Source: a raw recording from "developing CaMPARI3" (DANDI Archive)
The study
CaMPARI is a fluorescent calcium sensor that violet light converts permanently from green to red while calcium is high. It also dims reversibly when it binds calcium, the opposite sign to GCaMP. The authors expressed CaMPARI1 and candidate variants in mice with viral vectors and compared them by two-photon imaging of the living visual cortex.

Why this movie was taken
It is one of many recordings made to compare variants. This mouse (P60) received CaMPARI1 variant 14 by retro-orbital injection of a PHP.N-capsid virus. Imaging was at 950 nm, 80 µm deep by the recording's name, during visual stimulation whose type and timing are not stored. Left: fluorescence. Right: same area, with the fall below each pixel's 85th percentile in this clip shown as white, in units of estimated noise. The clip covers 0 to 59.6 s, 0.4 s a frame (12 raw frames averaged), from the end of the recording. It is a smoothed 172 x 172 px crop of a 512 x 512 field; crop and excerpt were placed using the authors' traces, not at random. Scale not recorded. Motion and bleaching are uncorrected; noise mottle, tissue movement, stray light or vessel shadows can also show on the right. No structure is labelled.

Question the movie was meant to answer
Does this variant's fluorescence change over time in the cortex during visual stimulation, and if so where, when and in which direction?

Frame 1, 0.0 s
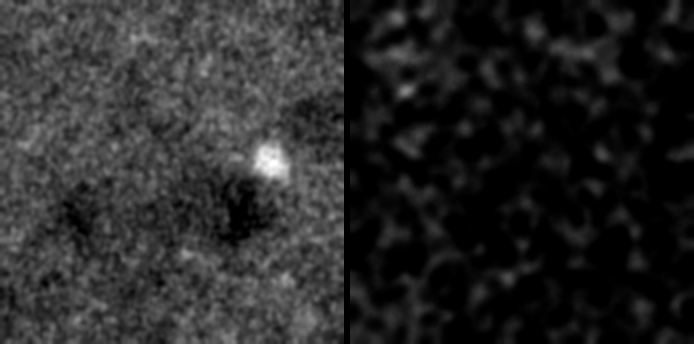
At 80 µm the imaging plane probably lies in layer 1 or near its border with layer 2, where apical dendritic tufts and incoming axons form a dense neuropil with few cell bodies. Neurons that took up the virus make CaMPARI1 variant 14, a green fluorescent protein coupled to calmodulin and its target peptide. When a neuron fires, voltage-gated channels admit calcium, calmodulin grips the peptide, and the protein dims until pumps clear the calcium and the sensor lets go. That release is slow: purified CaMPARI1 unbinds calcium at about 0.29 per second, a half-time near 2.4 s (PMC6202339), though variant 14 may differ. Activity should therefore appear as a fall in fluorescence, white in the difference view, that outlasts the calcium itself. Lasting green-to-red conversion needs violet light, and none is mentioned here, so the test is of reversible dimming during visual stimulation.

Now the neuropil glows diffusely, as expected if many fine processes, too small to resolve, carry the sensor. One compact body is far brighter, perhaps a strongly expressing soma or thick process, though nothing identifies it. The dark patches beside it and across the field lack sensor and could be vessels or unlabelled cells. The neuropil and the bright body both sit about 3 to 4% below their own bright levels, which the noisy difference view shows only as scattered mottle. So the clip does not open at its brightest state, and whether calcium sets that level is unknown.

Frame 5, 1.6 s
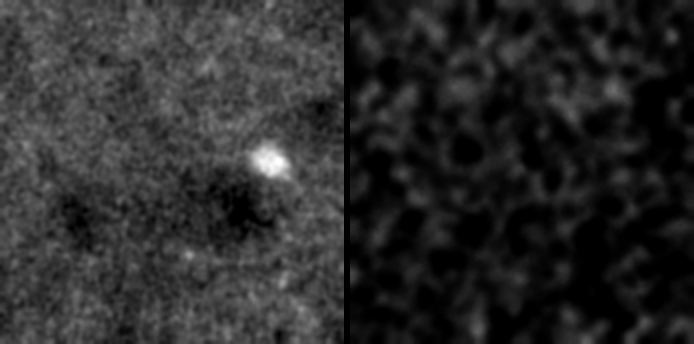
The neuropil may be starting to dim slightly. The difference view was quietest at about 0.4 to 0.8 s, then a weak, widespread haze built up over 1.2 and 1.6 s as the tissue lost a further 1 to 2% of its signal, mostly away from the large dark patches. If calcium drives this, many fine dendrites and axons are taking in a little calcium together, as shared synaptic input would make them do, and their summed dimming appears as haze rather than as any one process. Each spot is still no stronger than the mottle at 0.0 s, so only the gradual, shared fall hints at a response.

The bright body hardly falls further, but it is not at rest either: it stays about 4% below its own bright level, as it has since the start. The tissue does not slide measurably sideways, so a lateral shift is unlikely to make the haze, although a small change in depth could. A true response should deepen over the next seconds and then recover slowly.

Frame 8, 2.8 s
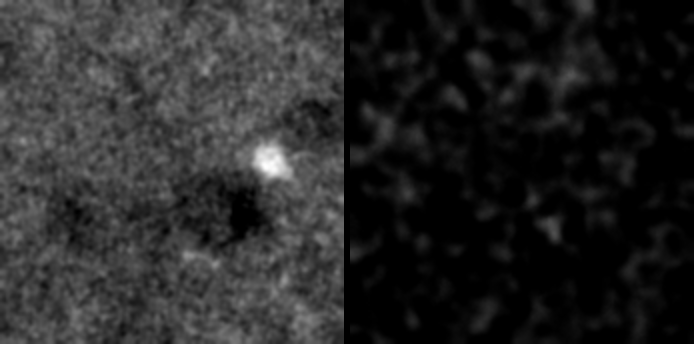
The neuropil has returned to its level at 0.4 s, so the faint haze did not grow into a response. It persists at 2.0 s, then thins through 2.4 and 2.8 s, leaving weak patches mainly in the tissue on the far side of the bright body from the large dark patch. A small shared calcium entry could do this, but a sensor that releases calcium as slowly as CaMPARI1 should stay dim for several seconds, so recovery within about a second argues against it unless variant 14 is faster.

A small change in depth or in the light reaching the tissue is at least as likely. The tissue does not slide sideways, and the dot-to-streak changes in a fine process below the large dark patch are no larger than noise, so nothing directly shows movement. The one compact spot of apparent dimming, at 2.4 and 2.8 s, lies within the dark patch itself, where little sensor is present to report calcium, and is probably noise or an edge effect. The bright body stays about 4% below its bright level, without the brief return seen in the neuropil.

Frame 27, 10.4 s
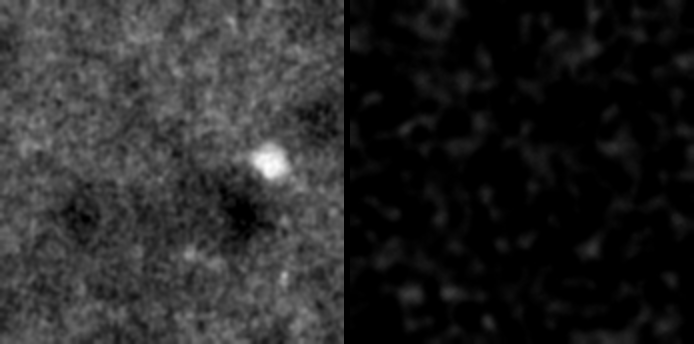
The neuropil rises to its brightest level so far, then dims again together with the bright body. The difference view thins to its emptiest at 6.4 and 8.0 s, when nearly all the tissue is at its own bright level, presumably with little calcium bound. Between 8.0 and 9.6 s the field loses about 2.4% of its signal, and it has barely recovered by 10.4 s. The bright body falls about 4% over the same second and is still low, though the difference view shows this only as faint mottle.

A shared fall in neuropil and body is what network activity would produce if calcium entered both, but a small change in depth or light would do the same, and light spreading from the surrounding neuropil could carry part of its fall into the body. The tissue has not slid sideways. With dips near 1.6 and 9.6 s, the first may be one turn of a recurring fluctuation rather than the start of a response.

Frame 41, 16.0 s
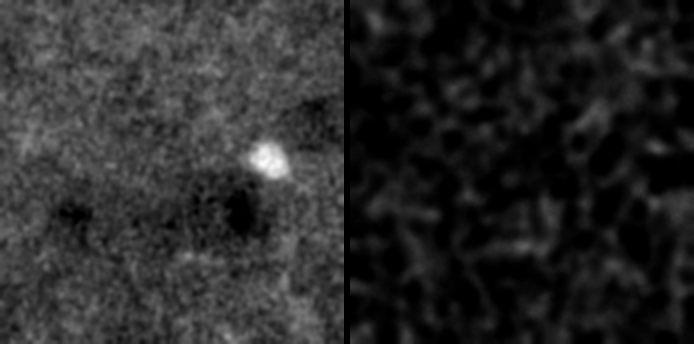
The neuropil has just dimmed together over much of the patch, the strongest candidate so far for a calcium response in this variant's expected direction. After a low stretch at 11.2 to 12.4 s, nearly all the tissue rose to its highest level yet at 14.8 s, then lost about 4% by 16.0 s as broad haze appeared. If calcium is the cause, shared synaptic drive is probably admitting it to many fine dendrites and axons at once. Whether a stimulus began then is unknown.

The bright body takes part: it was about 4% below its bright level from 10.8 to 12.4 s, recovered fully by 14.8 s, and is falling again at 16.0 s. The dark patches lose signal too, though less of it, as expected if what little they show comes from blurred light of the surrounding neuropil. A fall shared by everything that glows fits widespread calcium, but it fits a change in depth or light equally well. The tissue has not slid sideways. One sample cannot separate these, so persistence and the speed of recovery matter.

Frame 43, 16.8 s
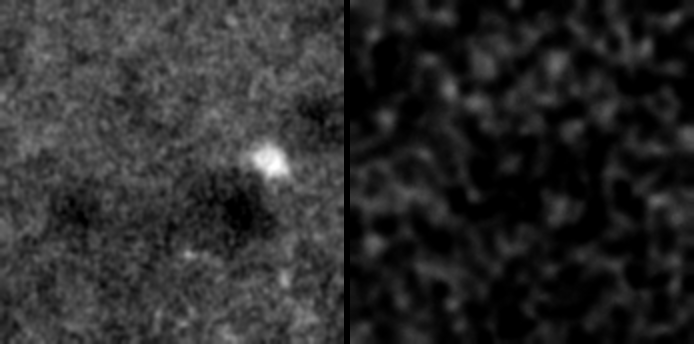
The neuropil dimming has persisted and deepened slightly, so it is more than a single-sample dip. The tissue reaches its low point at about 16.4 s, nearly 5% below the peak at 14.8 s, and stays there at 16.8 s, with haze strongest in the tissue on the far side of the bright body from its nearest field edge. If calcium is responsible, entry into many fine dendrites and axons now roughly balances the sensor's release of it, holding more sensor in its dim, calcium-bound state. Two neighbouring spots hold their places at 16.4 and 16.8 s and could be processes or boutons taking in more than their neighbours, but they are weak, and smoothing may make noise look persistent.

The bright body has fallen by about the same fraction as the neuropil, so it does not stand apart as a responder. The tissue has not slid sideways by as much as 2% of the body's width, which weighs against lateral movement. A change in depth or in light would still dim body and neuropil together.

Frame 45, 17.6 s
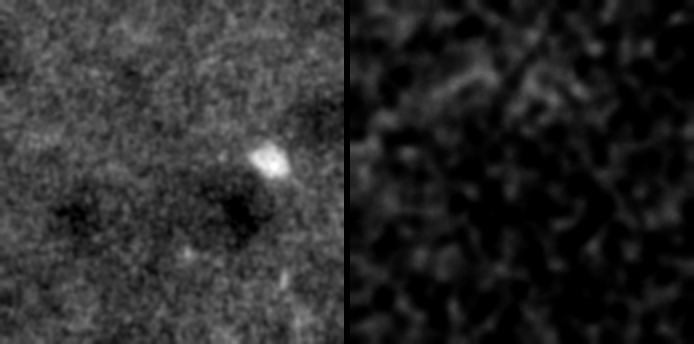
The neuropil is still near its low point. The tissue on the far side of the bright body has not brightened since 16.4 s, while the large dark patch and the tissue below it have started to, so the haze thins around them and lingers beyond. If calcium caused the fall, the sensor in those far processes is still largely calcium-bound, either because calcium is still entering or because CaMPARI1-type sensors release it slowly.

By 17.6 s the strongest remaining dimming forms a short, curved band where separate spots lay at 16.8 s. That could be a dendrite or axon holding more calcium than its neighbours, but it is weak and seen in only one sample.

The bright body is also still about 3 to 4% below its bright level. The unequal recovery across the tissue is harder to explain by a uniform change in light, though a slight tilt or change in depth could cause it. The tissue has not moved sideways, and the case for calcium remains unproven.

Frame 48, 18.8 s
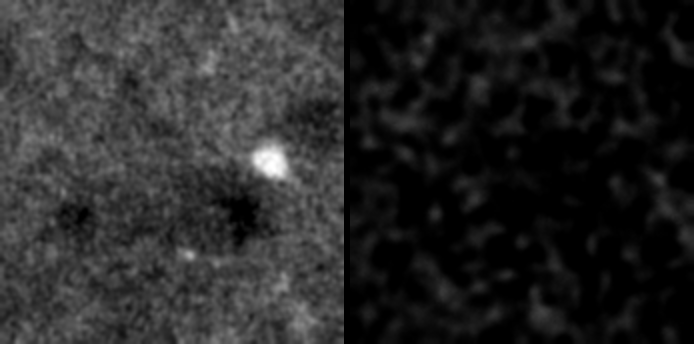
The neuropil is only now recovering from the dimming that began near 16.0 s, and by 18.8 s it has regained about a third of its loss. A fall within about a second and a half followed by a slower return would fit calcium entering many fine processes quickly and a sensor that gives it up slowly.

The bright body recovers sooner: from about 4% down at 17.2 s it is almost back to its bright level by 18.4 s, ahead of the neuropil. If calcium set both, the body took up little and cleared it first; a purely optical dimming should have lifted from both together. That difference slightly favours a real tissue signal, but it is small.

The curved band outlasted one sample: it was still there at 18.0 s, with its strongest part shifted along its length, then broke up by 18.4 s. Calcium lingering in one neurite could do this, but so could noise linked by smoothing. The tissue still shows no sideways slide.

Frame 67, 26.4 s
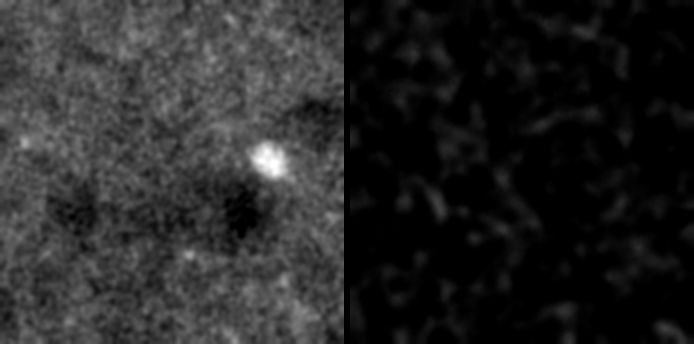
The neuropil brightened to another high point and then dimmed slightly again, probably one more turn of a slow cycle. Its recovery from the previous dip was complete only at about 22.0 s, some five seconds after the low point. Broad weak haze returned by 23.2 s, was deepest at 25.2 s, about 2% down, and is thinning at 26.4 s. Earlier low points came near 1.6, 9.6 and 16.8 s, so the dips recur roughly every 7 to 8 s.

Repeated visual stimuli could produce such a rhythm by driving calcium into many fine processes at once; related mouse experiments with this sensor showed 4 s gratings separated by 4 or 8 s of grey (PMC9871923). Stimulus timing here is unknown, though, and in other work cortical vessels dilate and constrict spontaneously about every ten seconds, which could shade or shift the tissue. The bright body follows the same cycle, about 4% below its bright level at 24.8 and 25.2 s and mostly recovered by 26.0 s, so it shares the fluctuation rather than standing outside it.

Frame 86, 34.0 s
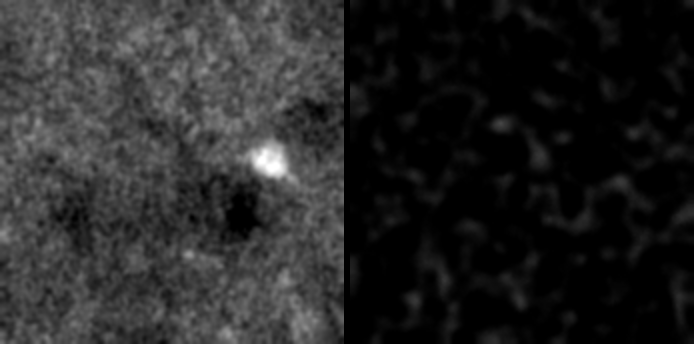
The neuropil brightened again and then dimmed only faintly, so the 7 to 8 s rhythm I proposed at 26.4 s now looks less secure. The haze cleared through 28.8 s and was nearly absent at 30.4 s. The next dip, at 31.6 s, took less than 1% of the signal and had gone by 32.8 s; the tissue is dimming again at 34.0 s, about 1% down. Calcium entry into many fine processes could differ in size from cycle to cycle, but such faint dips suit irregular spontaneous activity, small changes in depth or noise at least as well as regularly spaced stimuli.

At 34.0 s some of the dimming follows the rim of the large dark patch, including just below the bright body, where there is less sensor to report calcium. The bright body reached one of its highest levels at 30.8 s and has slipped only slightly since, so both it and the neuropil spent this stretch near their bright, presumably low-calcium state.

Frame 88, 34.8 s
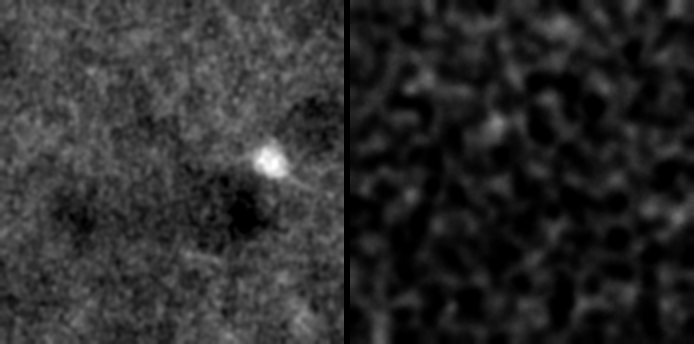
The neuropil is dimming together over nearly the whole patch, so the weak haze at 34.0 s was the start of a larger fall. The haze strengthens at each step through 34.4 and 34.8 s, and the tissue itself is now about 3.5% darker than at 33.2 s. If calcium is the cause, shared input is probably opening channels in many fine dendrites and axons at once, and entry is still outpacing the sensor's release of it.

One compact spot in the neuropil, on the side of the bright body away from the large dark patch, holds its place in all three samples and grows. It could be a more active process, but a curved band joining it at 34.4 s has already broken up.

The bright body is falling too, by about 4% since 33.2 s, almost exactly the neuropil's fraction. So far this is one shared event: calcium entering body and fine processes together would do it, and so would a change in depth or light. The tissue has not slid sideways. Persistence and recovery now matter.

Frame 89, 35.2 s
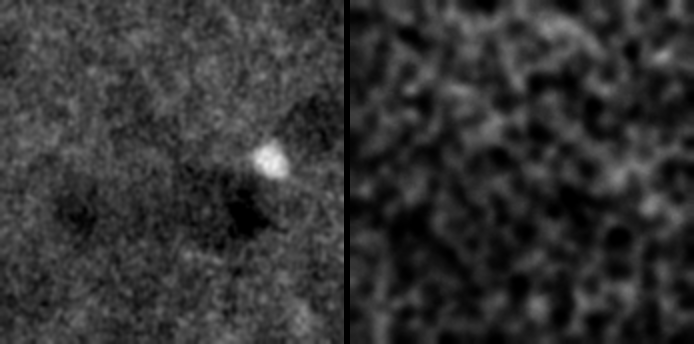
The neuropil is still dimming together, now about 5% below its level at 33.2 s, with haze joining former spots into a mesh across most of the patch. A fall continuing over four samples is more than flicker. If calcium drives it, channels are still admitting it to many fine processes faster than it is cleared, shifting more sensor to its dim state.

The compact spot I suggested might be a more active process no longer stands out: it has spread and weakened slightly while its surroundings dimmed, so it gives little evidence of a single responding neurite.

The bright body is now falling faster than the neuropil: it has lost about 7%, with its lower edge, beside the streak, down about 8% and its upper part about 5%. A body that dims more than its surroundings cannot be explained by the shared change alone. Calcium entering the body, perhaps first on the side where the process leaves, would do it, and the streak fading at the same moment would fit. A change in depth remains possible, but the field has not slid sideways. Recovery remains to be seen.

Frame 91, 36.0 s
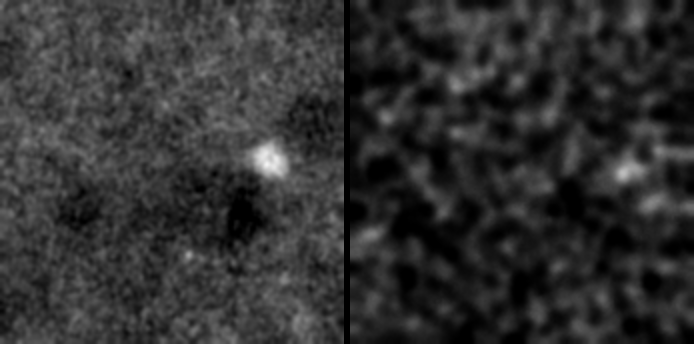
The neuropil has just passed its low point, about 5% down at 35.6 s, and is beginning to brighten, while the bright body stays at its own low. If calcium drove the fall, release now slightly exceeds binding in many fine processes.

The body has lost about 8% of its signal. The loss is deepest at its lower edge, down about 11% at 35.6 and 36.0 s and the strongest local dimming in the patch, but the upper part is down about 5% as well. A weaker spot in the tissue just beyond the lower edge also persists. Calcium entering a soma or thick process unevenly, more on the side where the thin process leaves, would give this pattern.

A tissue shift explains it poorly. A body sliding away from its dimmed side should brighten at the opposite edge, and that edge dims instead; the surrounding tissue shows no measurable slide. Its apparent displacement is simply its lower edge fading. A tilt or change in depth is not excluded.

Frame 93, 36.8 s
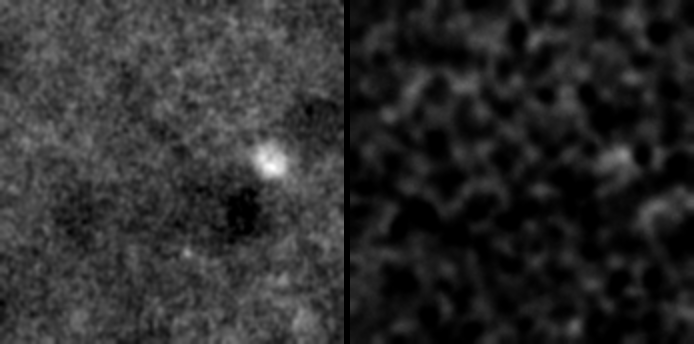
The neuropil is brightening slowly and has regained about a third of its loss by 36.8 s, while the bright body has not recovered at all. The haze thins through 36.4 and 36.8 s. If calcium caused the fall, the fine processes are clearing it and the sensor is letting go at a pace that suits its slow release.

The body stays about 8% below its level at 33.2 s, but the loss has spread within it: the lower edge has brightened by about half of what it lost, while the upper side has darkened to its lowest point so far. Calcium that entered near the lower edge and then spread through a soma or thick process could do this, with the sensor where it first arrived releasing sooner. A body sliding back would brighten one edge and darken the other in just this way, but neither its outline nor the tissue around it moves enough. Slow rotation or a change in depth is still possible.

A patch in the tissue just below the body, present since 35.6 s, persists as a faint arc. It could be a neurite still holding calcium.

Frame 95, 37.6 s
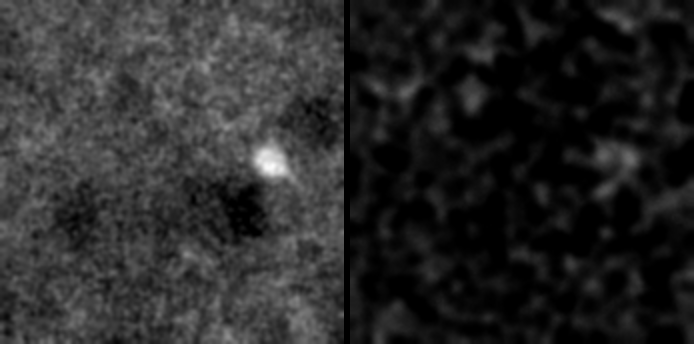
The neuropil has regained about half of its loss, two seconds after its low point, while the bright body stays dim, so the two are now out of step. A half-recovery of two seconds is close to what calcium release from CaMPARI1 would allow (half-time near 2.4 s, PMC6202339), which fits a calcium signal without proving one.

The bright body remains about 7% below its level at 33.2 s, and its brightness above the surrounding neuropil is down by about a sixth. A shared optical change should have lifted from it as it lifted from the neuropil, so the body's own dimming is now the clearest sign of local activity in the clip. In the difference view the loss forms a hook over its upper part and around toward the edge facing the large dark patch, then breaks into spots, but upper and lower parts are both darker than before. A thick process or soma that keeps receiving calcium, or clears it more slowly than fine neurites, would behave this way.

The arc I noted at 36.8 s is fading. A new compact patch of dimming in the far neuropil holds at 37.2 and 37.6 s, where the tissue itself looks slightly darker; it could be a local calcium rise or noise.

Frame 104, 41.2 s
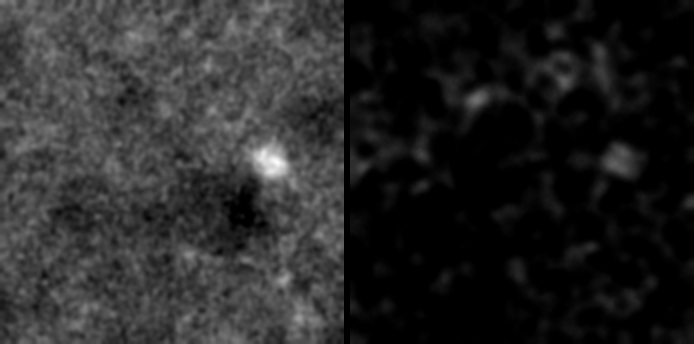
The bright body remains dimmed while the neuropil around it approaches its bright level, and the loss now fills much of the body. The body has stayed 6 to 8% below its level at 33.2 s from 35.2 through 41.2 s, and its brightness above the surrounding tissue is down by a fifth at 40.8 and 41.2 s, its lowest in the clip so far. The hook of dimming persists through 38.4 and 38.8 s, contracts toward one side by 40.0 s, then becomes a compact patch at 40.8 and 41.2 s. That weakens my stress on the hook's shape at 37.6 s: the whole body is involved.

If the body is a soma or thick process, calcium is probably being renewed or cleared slowly there while finer neurites empty. Six seconds without recovery is longer than slow release from the sensor alone should last, so it points to continuing entry, as repeated firing would give. A bright body in another recording of this variant dims in a similar way for several seconds, and more deeply. A slow change in depth could also dim the body, but its outline and the tissue's texture stay nearly the same.

The far neuropil patch seen at 37.6 s had faded by 38.4 s, but a compact spot is back near the same place at 41.2 s.

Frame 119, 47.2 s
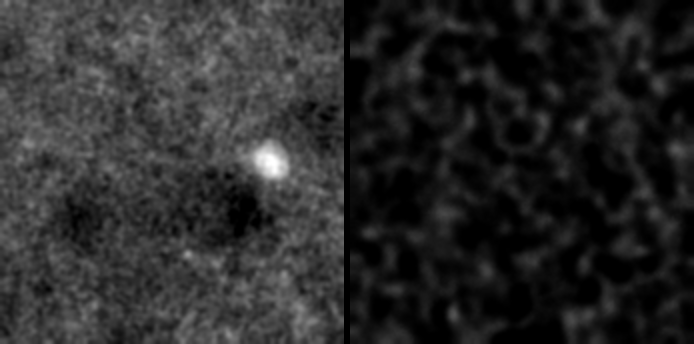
The bright body recovers after 41.2 s and, as it does, two compact parts of the far neuropil dim while most of the tissue stays near its bright level. The spots are faintly present at 41.2 s, strengthen by 42.4 s, when the larger is about 6% darker, weaken at 43.2 s and are gone by 44.0 s. Apart from the body they are this clip's clearest local candidates for calcium entry. Clusters of dendrites or axons sharing input could admit calcium and clear it in about two seconds, although return within about a second of the low point is quick for a sensor like CaMPARI1. A sensor-poor structure drifting into focus and straight back out is the alternative.

The body regains most of its loss by 44.0 s and the rest by about 45.2 s, so its dimming lasted some ten seconds in all, about six of them near its lowest. A fall in about a second, a long low phase and a slower return is what repeated firing and a slowly releasing sensor would give.

By 47.2 s, weak haze has returned across the neuropil, about 12 s after the last broad low point, so the dips do not keep a steady 7 to 8 s rhythm. One sample cannot yet show whether this is a new fall.

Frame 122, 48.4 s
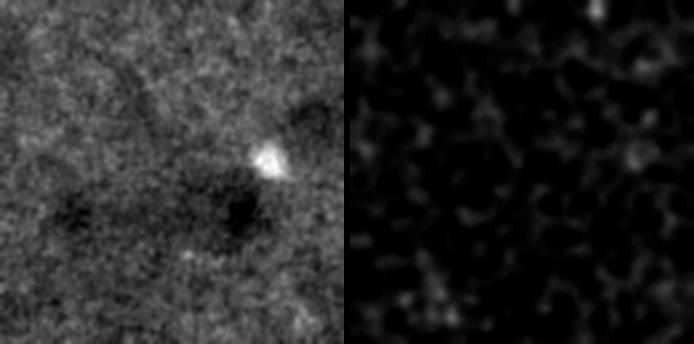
The neuropil is climbing back toward the level it held before 47 s, so the haze at 47.2 s was a brief dip, deepest at 47.6 s, not the start of a sustained fall. It thins through 48.0 and 48.4 s. A small shared calcium entry into many fine processes could do this, but a recovery that is more than half complete within a second is faster than CaMPARI1 releases calcium, so it suits an optical change or a faster variant better.

A thin, dark oblique line stands out in the far neuropil at 48.0 s. It is a lasting feature, faintly present since the first seconds, so it more probably marks a sensor-poor capillary or its shadow than a neurite filling with calcium, and it does not show that the depth has changed.

The bright body has dimmed again, by about 4% since 45.6 s, over its upper and lower parts alike, although the difference view shows it mainly at the edge away from the large dark patch. It has not yet begun to recover with the neuropil, as in the larger episode. A compact spot at the edge of the far neuropil also persists from 47.6 s; its cause is open.

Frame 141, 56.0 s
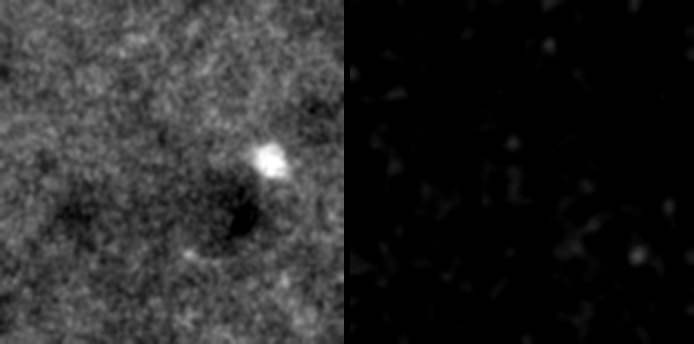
The neuropil has settled at its steadiest bright level so far, presumably with little calcium bound to the sensor. The haze thins step by step from 49.6 s, and only isolated weak spots remain at 54.8 and 56.0 s. If calcium set the earlier level, slow brightening over several seconds would mean entry into many fine processes has fallen and the sensor has emptied. Drift to a depth richer in sensor could raise the signal too. Bleaching would lower it, so it is not dominating here.

No broad dip appears near 55 s, about 8 s after the one at 47.2 s, which further weakens the stimulus-like rhythm I proposed at 26.4 s.

The bright body again outlasted the neuropil: it stayed about 4 to 5% below its bright level until 50.4 s, well after the neuropil had recovered, then brightened by 51.2 s and reached its own highest level at 56.0 s. Slower clearance or continued entry in a thick compartment would explain the delay, but the loss is small. The one arc of dimming at 54.8 s lies over the sensor-poor dark patch, where it can hardly report calcium.

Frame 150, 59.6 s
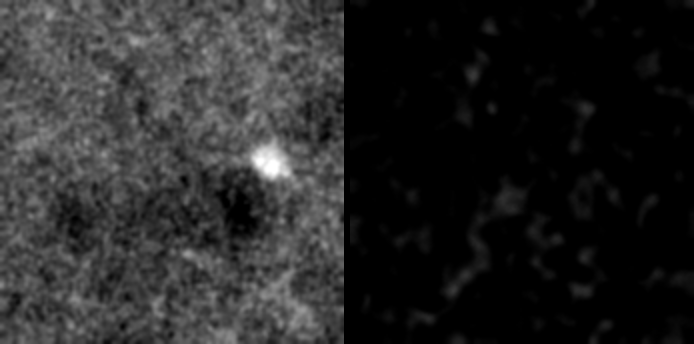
The neuropil dimmed weakly once more and had recovered as the clip ended, so the steady level I described at 56.0 s was only a pause. Haze builds from 56.8 s, is broadest at 57.6 to 58.4 s, when the tissue is about 2% down, then clears by 59.6 s. If calcium drove it, many fine processes took in a little, but the dip is no stronger than earlier wander and recovers faster than CaMPARI1 would allow. The bright body slips by about 3% over the same time from its highest level, without a separate dimming of its own.

A winding line of dimming remains below the tissue between the dark patches at 59.2 and 59.6 s, ending in a compact spot. It could be a neurite holding calcium, but it is weak and seen only at the clip's noisier end.

Overall, fluorescence falls and recovers repeatedly in the expected direction. The best candidate for calcium is the bright body, which dimmed from about 34.8 s and recovered only by about 45 s, long after its surroundings began to brighten. Without stimulus timing this clip does not establish a visual response.

